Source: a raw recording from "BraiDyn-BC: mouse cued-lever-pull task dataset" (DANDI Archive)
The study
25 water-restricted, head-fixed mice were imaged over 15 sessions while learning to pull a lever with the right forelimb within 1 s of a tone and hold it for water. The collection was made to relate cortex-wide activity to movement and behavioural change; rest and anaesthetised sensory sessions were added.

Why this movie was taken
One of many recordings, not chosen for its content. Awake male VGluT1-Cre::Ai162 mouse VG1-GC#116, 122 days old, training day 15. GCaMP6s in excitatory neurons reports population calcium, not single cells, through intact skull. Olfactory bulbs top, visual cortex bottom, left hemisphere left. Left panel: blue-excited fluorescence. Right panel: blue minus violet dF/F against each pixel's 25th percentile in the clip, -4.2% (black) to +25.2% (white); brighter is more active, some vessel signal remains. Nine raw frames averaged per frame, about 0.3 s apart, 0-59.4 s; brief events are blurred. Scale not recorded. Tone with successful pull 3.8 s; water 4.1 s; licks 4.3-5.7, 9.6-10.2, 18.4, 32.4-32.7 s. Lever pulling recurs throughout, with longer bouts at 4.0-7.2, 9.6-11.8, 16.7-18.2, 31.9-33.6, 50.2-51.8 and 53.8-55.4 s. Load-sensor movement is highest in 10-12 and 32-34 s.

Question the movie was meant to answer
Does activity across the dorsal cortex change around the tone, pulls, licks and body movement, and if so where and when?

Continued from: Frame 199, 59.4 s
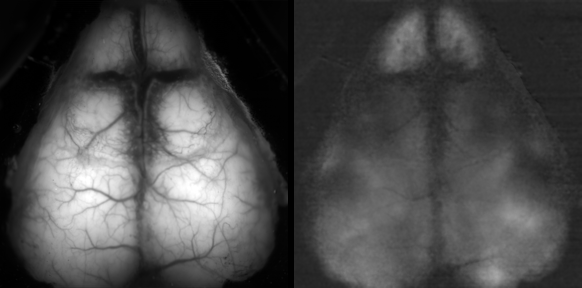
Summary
Excitatory neurons across the dorsal cortex carry GCaMP6s, so summed firing and synaptic drive appear as regional calcium, with some vascular signal. In other work, thalamic and callosal pathways link areas and hemispheres; here most patterns were bilateral.

The cortex cycled around self-paced lever pulls, long and brief. Posterior visual cortex burst strongly nine times (3.0, 20.7, 22.8, 25.5, 27.9, 41.1, 42.3, 46.5, 48.9 s), usually with medial motor-retrosplenial activity; frontal motor cortex usually rose with it or one to two frames later. A pull followed each burst within 0.3-1.5 s. Probable limb-trunk somatosensory cortex then rose with the pull and fell after it. Pulls at 16.7, 31.9, 34.7, 38.8 and 53.8 s had no strong burst in the second before, so the burst is not obligatory. Deep troughs followed some active periods (19.5, 43.8 s), probably combining withdrawn input, inhibition and blood-volume change. The olfactory bulbs rose about 0.6 s behind pulling and were usually low during visual bursts. The sagittal sinus flashed only around pulls, in keeping with vascular change or brain movement during effort. In other mice, fluorescence from GFP, which does not report calcium, also changes at movement onset [PMC12119086].

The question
Largely yes for pulling. Bilateral limb-trunk somatosensory cortex rises within about 0.3 s of pull onset and peaks about 0.6 s after it, on average, including at brief pulls (0.6, 21.6, 29.1, 39.6, 43.2 s). Its one small peak away from a pull, about 3% at 48.9 s, came with a visual burst. Probable forelimb cortex averaged higher on the left in five of the six long bouts, fitting right-forelimb feedback, but the bias is modest, was absent at 50.2-51.8 s and reversed in some brief pulls, so posture or whole-body movement must contribute. Visual and frontal activity changes mostly before pulls. Anterolateral activity at 34.2 s may be orofacial, but licking overlaps or closely adjoins pulling. Most pulls had no tone or water, so neither is needed for the pull pattern; what tone and reward add cannot be judged from one rewarded trial.

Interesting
1. All nine strong visual bursts preceded a pull by 1.5 s or less; a randomly placed burst would do so about 44% of the time. They could mark arousal or movement preparation. I am fairly sure of the timing in this minute, but less of its generality: in this mouse's day-2 recording visual cortex was not selectively raised before pulls, although limb cortex and the sinus behaved alike. Whole-session data with pupil and whisker video would test it. Clear frontal leads were rare (25.2 s).

2. The bulbs brightened after pulls and dropped sharply between some of them (36.6, 52.5, 56.4 s). Sniffing could do this; in other mice locomotion raises breathing rate and olfactory-bulb oxygenation [PMC6893036], so a blood contribution is possible. Nasal-airflow recording and a calcium-independent fluorophore control would help.

3. A lateral zone stayed low while neighbouring areas were active. At 42.9-47.4 s it lay close to cortex driven by right-whisker stimulation in this mouse under anaesthesia; at 34.2 s it lay farther forward, so it may not be one area. Local inhibition or reduced whisker input could explain it. The sensory map rests on three stimuli, so I am moderately sure of the area and unsure of the mechanism. Whisker tracking and interneuron imaging would help.

